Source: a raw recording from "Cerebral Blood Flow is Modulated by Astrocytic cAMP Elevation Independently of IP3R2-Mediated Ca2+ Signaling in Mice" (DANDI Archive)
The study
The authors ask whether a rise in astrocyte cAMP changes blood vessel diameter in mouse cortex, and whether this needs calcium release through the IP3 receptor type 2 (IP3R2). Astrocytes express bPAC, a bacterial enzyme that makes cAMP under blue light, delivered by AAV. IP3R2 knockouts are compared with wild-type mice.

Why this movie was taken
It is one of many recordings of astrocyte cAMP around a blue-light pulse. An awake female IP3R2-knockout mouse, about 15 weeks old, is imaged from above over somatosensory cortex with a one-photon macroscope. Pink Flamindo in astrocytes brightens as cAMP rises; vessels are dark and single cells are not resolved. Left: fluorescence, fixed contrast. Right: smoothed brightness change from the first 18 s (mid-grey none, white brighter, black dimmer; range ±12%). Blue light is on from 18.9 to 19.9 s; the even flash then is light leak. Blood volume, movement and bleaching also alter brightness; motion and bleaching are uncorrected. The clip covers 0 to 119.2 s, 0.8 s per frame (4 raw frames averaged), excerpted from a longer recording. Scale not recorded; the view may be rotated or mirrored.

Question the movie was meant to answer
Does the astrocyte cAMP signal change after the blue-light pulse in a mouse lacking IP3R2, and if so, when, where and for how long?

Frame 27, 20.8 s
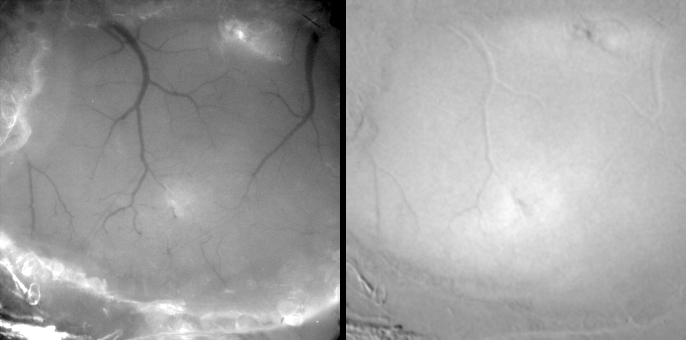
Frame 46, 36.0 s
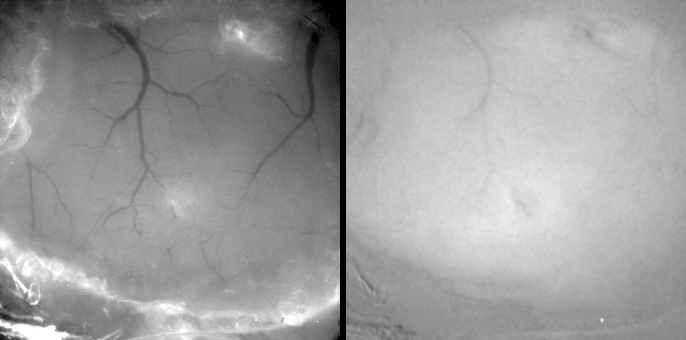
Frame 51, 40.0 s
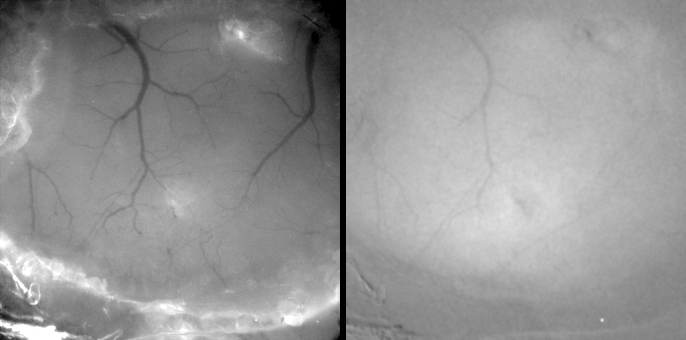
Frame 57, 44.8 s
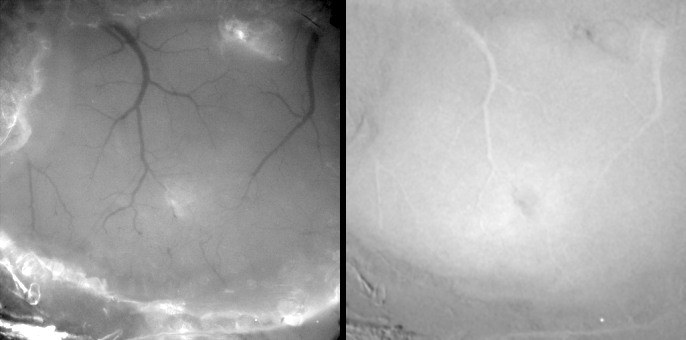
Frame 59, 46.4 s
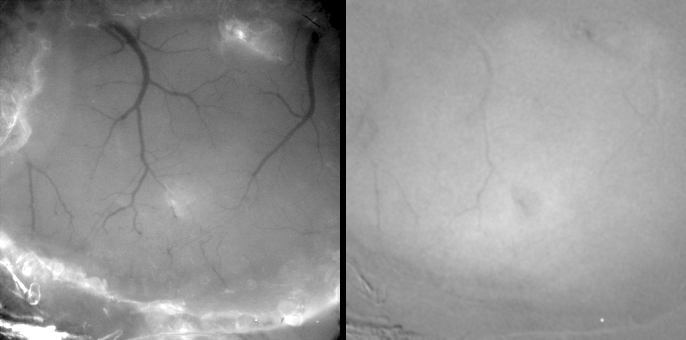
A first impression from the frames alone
The strongest early response turns into a relative hole as the signal decays. Seen: at 20.8 to 30 s the halo around the inner patch is among the most raised tissue, and only a narrow slit at its core gains less. From about 46 s the low-gain core looks broader and softer, and by 64 to 77.6 s it is a relative hole. Two weakly raised lobes remain beside it, one toward the lower margin and one toward the second tree. A fixed autofluorescent background would scale down with the signal but should not widen. Inference: astrocytes near a possible injection site may make cAMP fastest and also clear it fastest, for example through PKA-activated phosphodiesterases, reactive-astrocyte changes or more local blood. An alternative is sensor saturation: the flanks would then hold more cAMP than their early brightness showed, and so fall later. The notes mention the lower gain at 52 s but not the widening.

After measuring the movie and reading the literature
Bright cortex patch loses its cAMP signal sooner
In both recordings of one mouse, a small patch of cortex that brightens strongly after a blue-light pulse loses its astrocyte cAMP signal about 6 to 10 seconds sooner (at half decay) than the tissue on two of its sides; why it does so is untested.

The cause of this effect could not be tested: there is no histology, graded light or drug. What is seen is solid in one mouse, in 2 of 2 recordings; a similar spot appears in 1 of 4 other mice.

After the blue pulse, astrocytes across the window brighten within a second or two, hold for about 15 s and then fade over the next minute. The first reader noticed that a small bright patch, ringed by the strongest early responders, becomes a relative hole. It does. The ring 16-28 px from the patch gains most (10.0%), the core 9.0%; at 72 s the core keeps 17% of its plateau, the ring at 28-55 px 29%, the east lobe 39%. With motion corrected and each pixel set to its own plateau, the dip reaches 10 percentage points, and none of 60 control positions is deeper. A scan given no position finds the same pixel in both recordings, and the fine structure of the two fade maps agrees (r=0.92).

Two corrections. The hole is open: fade time also runs across the field, and the northwest halo fades with the core. The widening is mostly apparent, a fixed low-gain slit over a fast-fading spot of nearly constant size.

Autofluorescence, movement and focus do not explain it. Vessels darken at plateau but have recovered when the dip is deepest; capillary blood and depth mixing remain open. A small late offset allows a minor bleaching part.

I lean, at about 0.4, to a sensor-limited plateau over a patch with less bPAC activity per sensor, perhaps an injection spot. The near-constant delay to the southwest lobe fits this. Two results go against it: the east lobe's curve is stretched, not just delayed, and the blue leak is strongest at the patch, so lower light dose is not the reason. Faster local cAMP removal is a live alternative, about 0.28.

The spot in another mouse is in a wild type, near the window edge, inside a faint ring in the resting image. Three other mice have none, so this is neither general nor an IP3R2 effect.

The source paper was not readable. The nearest paper opened, on Pink Flamindo, shows in cultured cells that peak and duration depend on light duration; it does not map fade time in tissue. The modest new point is that amplitude and duration maps can disagree locally.

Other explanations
1. Faster cAMP removal in patch astrocytes (phosphodiesterase, reactive change). FOR: core-to-east stretch; most leak light at the core without longer duration. AGAINST: core-to-southwest near-constant delay; no direct test. About 0.28.
2. Local blood volume. FOR: single wavelength; vessels do darken at plateau (contrast -4.7 to -4.9 in 295, -4.9 to -5.1 in 294). AGAINST: by 67-77 s vessel contrast is back at or above baseline (-4.6 and -4.7; near the patch -4.4 and -4.4, against -4.3 and -4.6), so no darkening of nearby vessels accompanies the deepest dip. Fast swings after the pulse are not larger in the core (1.00-1.02) than elsewhere, while vessels, the positive control, are (1.22-1.25). Before the pulse the control failed (vessels 0.97-0.99, core 1.24-1.33), so that part is uninformative. Capillary blood not excluded. About 0.1.
3. Fixed autofluorescence. Explains the permanent slit; cannot alter plateau-normalised decay. Rejected as sole cause.
4. Movement or focus. Shifts are small. Vessel sharpness varies by under about 5% in both recordings with no trend matching the dip. Patch sharpness falls about 8% at plateau and then recovers, the opposite time course to the dip and expected from the low-gain slit. Under 0.03.
5. Bleaching by the flash at the core. A residual core offset exists at 104-119 s (-0.25 and -0.27%), against -0.77 and -0.90% at 67-77 s: a minor part at most. About 0.07.
6. Depth or scatter mixing. Not testable in one-photon data. About 0.12.

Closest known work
NEAREST OPENED: PMC5544736 (passages), the Pink Flamindo paper. Same sensor; with bPAC in HeLa cells peak and duration depend on light duration; in vivo astrocytes with drugs. Left as new: a spatial mismatch between early amplitude and duration in cortex, in 2 of 5 mice.
PMC8522238 (opened, passages): bPAC and PACmn in neurons; currents saturate; longer pulses give larger and longer currents (shown for PACmn); bPAC half-decay 10 s. Differs: neurons, channel readout, no tissue map.
PMC10944330 (opened, passages): AAV raises GFAP near the injection site in proportion to expression. Possible cause of altered tissue; differs: neuronal promoter, no cAMP.
PMC10487464 (not opened; abstract): astrocyte Gq-GPCR and cortical vessels; calcium, not cAMP.
PMC9858506 (not opened; abstract): regional cAMP heterogeneity in heart; other organ and stimulus.

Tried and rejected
Motion correction, late-map subtraction and quadratic surround, three normalising windows: dip kept, though late-map subtraction shrinks it by about a quarter. Focus: no matching drift. Slow vessel darkening: present at plateau, gone when the dip is deepest. Fast-swing test: valid only after the pulse; its positive control failed before it. Light dose: rejected as the cause of the dip, because the core has more leak light. Pure delay: mixed, delay to southwest, stretch to east; bleaching weakens this test. Rejected as claims: genotype effect, a closed hole, strong widening. A check failed on a print statement and was rerun as a check.
PROCESSING: averaging 4 raw frames (0.8 s) cannot make a difference of 6-10 s. Smoothing of the right panel blurs and would shrink, not create, the dip; the left panel gives it too. Contrast and gamma were inverted; the patch is not clipped outside the flash frames. The excerpt ends at 119 s, so bleaching cannot be fitted well. One-photon depth mixing could shape the dip and cannot be excluded.

